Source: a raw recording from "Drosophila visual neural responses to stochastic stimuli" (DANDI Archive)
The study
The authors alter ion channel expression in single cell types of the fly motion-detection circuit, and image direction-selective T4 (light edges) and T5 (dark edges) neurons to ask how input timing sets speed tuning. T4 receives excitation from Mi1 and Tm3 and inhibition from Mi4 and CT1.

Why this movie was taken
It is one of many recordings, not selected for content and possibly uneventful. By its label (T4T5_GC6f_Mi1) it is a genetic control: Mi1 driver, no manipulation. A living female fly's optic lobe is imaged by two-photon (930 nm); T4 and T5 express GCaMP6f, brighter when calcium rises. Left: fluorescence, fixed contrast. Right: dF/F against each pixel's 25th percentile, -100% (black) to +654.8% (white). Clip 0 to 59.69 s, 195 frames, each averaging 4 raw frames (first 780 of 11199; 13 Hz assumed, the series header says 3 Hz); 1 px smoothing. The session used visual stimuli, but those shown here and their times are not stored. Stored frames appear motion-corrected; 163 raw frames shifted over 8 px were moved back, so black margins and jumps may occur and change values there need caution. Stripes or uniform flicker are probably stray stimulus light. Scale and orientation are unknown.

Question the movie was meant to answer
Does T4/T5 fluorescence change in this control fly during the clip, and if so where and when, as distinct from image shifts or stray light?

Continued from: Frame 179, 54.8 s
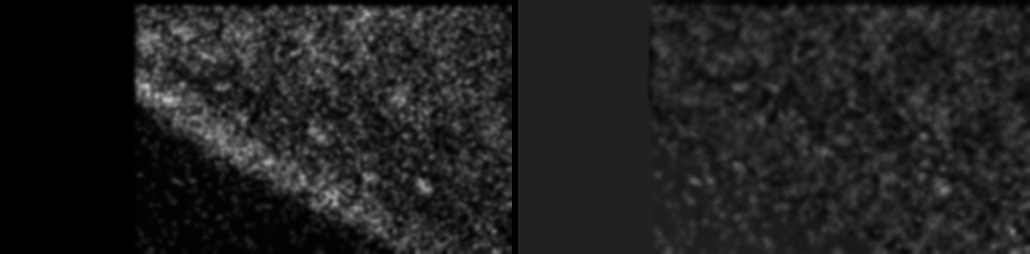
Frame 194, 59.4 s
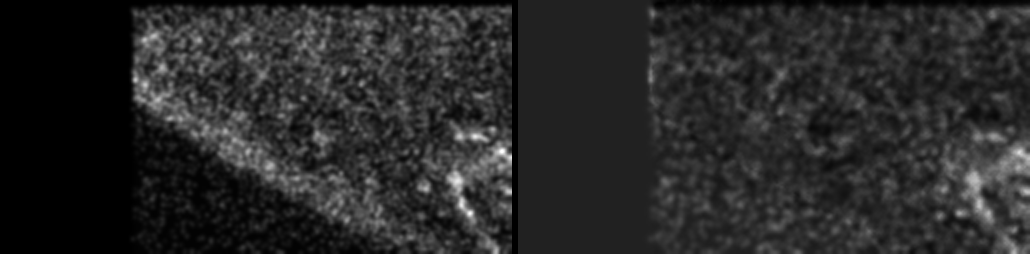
T4/T5 processes begin to respond to a third increase of light. The unlabelled region starts to brighten at about 57 s. Patches then light in the neuropil far from the band at 57.8 s and fade into a diffuse haze by 58.5 s, much as patches there did at 9.2 to 10.2 s. By 59.4 s a forked strand, probably a neurite bundle, stands near the band's far end, in the same place and with much the same shape as at 11.4 s. The sequence so far repeats the first light sweep about 48 s later, so the light edge probably moves in its original direction. The dense band has not yet brightened; in the first sweep it followed the forked strand by about half a second.

At 57.8 and 58.5 s dF/F falls along the band's outer side and rises just inside it, because the band has drifted slightly toward the neuropil; this is displacement, not a response.

The small persistent spot and the third compact spot both brighten at 56.3 s, before the light changes, so their flicker is not tied to the stimulus. Responses have now followed each change of light in the recording.

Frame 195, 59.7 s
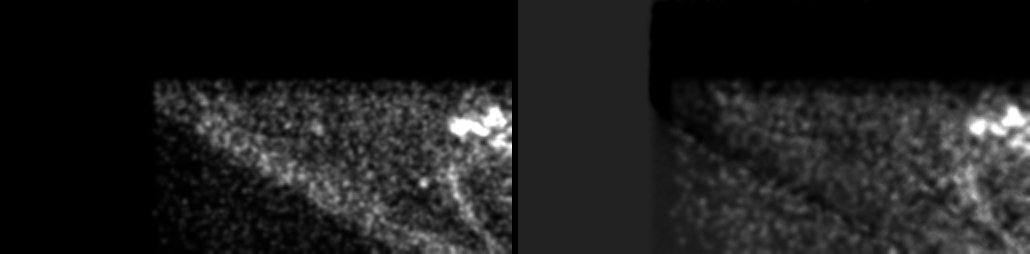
The third light response reaches the deeper cluster: structures near the field edge opposite the dense band brighten to saturation in about 0.3 s. This is the place that saturated at 11.7 s and lit again at 35.1 s, and the forked strand that preceded it at 59.4 s dims as it rises, the same order as in the first sweep and the reverse of the second. Terminals that fire at the same point of each light sweep are showing a visual calcium response, most likely to a light edge moving again in its first direction.

A wide empty margin opens at the same moment, as it did at 11.7 s. Because it tends to appear when the bright response does, it may be the stored alignment slipping on that brightness, or the fly moving to the stimulus. The dense band has not brightened; a dark dF/F line along its outer side is a small displacement toward the neuropil, not falling calcium.

The clip ends before the dense band's turn would come. Across it, T4 and T5 respond to each change of light, while the dense band responds only to increases.

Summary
T4 and T5 neurons detect moving light and dark edges, and GCaMP6f brightens when their calcium rises. In this control fly they respond each time the screen light changes and are otherwise near rest. The unlabelled region beyond the dense band acts as an accidental light meter: it rises about threefold from 8.6 to 15 s, falls from 21 to 26 s, rises from 32 to 37 s, falls from 45 to 49.5 s and rises again from 57 s.

During the first two rises the dense band brightens two- to threefold across its width for about a second (12.0 to 13 s, 33.5 to 34.8 s), while its width hardly changes. It stays at rest during the falls wherever it is visible. It is therefore probably medulla layer 10, where T4 dendrites lie (PMC6797552). Strands and clumps in the deeper neuropil, probably chiasm bundles and terminals, light during rises and falls, as expected of T4 and T5 together.

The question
Yes: fluorescence changes with calcium, in the dense band at 12.0 to 13 s and 33.5 to 34.8 s, and in the deeper neuropil at 9.2 to 13.5, 22.8 to 26.5, 32.9 to 38.5, 45.5 to 48.3 and 57.8 s to the end. The same structures light again at matching points of each sweep, and two other control flies with little displacement respond at the same times.

Stray light is the slow, uniform part, seen without labelling. Displacement accounts for the thin dF/F lines on the band's border, the black margins and a slow late drift. The large margins coincide with responses, so brightness near them is unreliable; whether they are fly movement or alignment slips is not settled. The stimulus itself is inferred, since its record is missing.

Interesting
1. The band's wave runs from its far end to its near end at 12.0 to 12.9 s, but from its middle to its far end at 33.5 to 34.5 s. The deeper pattern also replays backward (35.4 s matches 11.4 s, 47.1 s matches 24.0 s). Light and dark edges moving one way and then the other would explain this. Confidence is high for stimulus-driven activity and moderate for edge direction. The stimulus log would test it.

2. The band responds only to brightening, which separates T4 from T5 in a fly that labels both. Confidence is fairly high, although margins hide part of the band in both falls. Labelling T4 alone would test it.

3. Three compact spots flicker in place, not clearly in step with the light. They are probably neurites or terminals, but whether they are active is uncertain; focus or noise may suffice. Imaging with a calcium-insensitive red marker would test this.

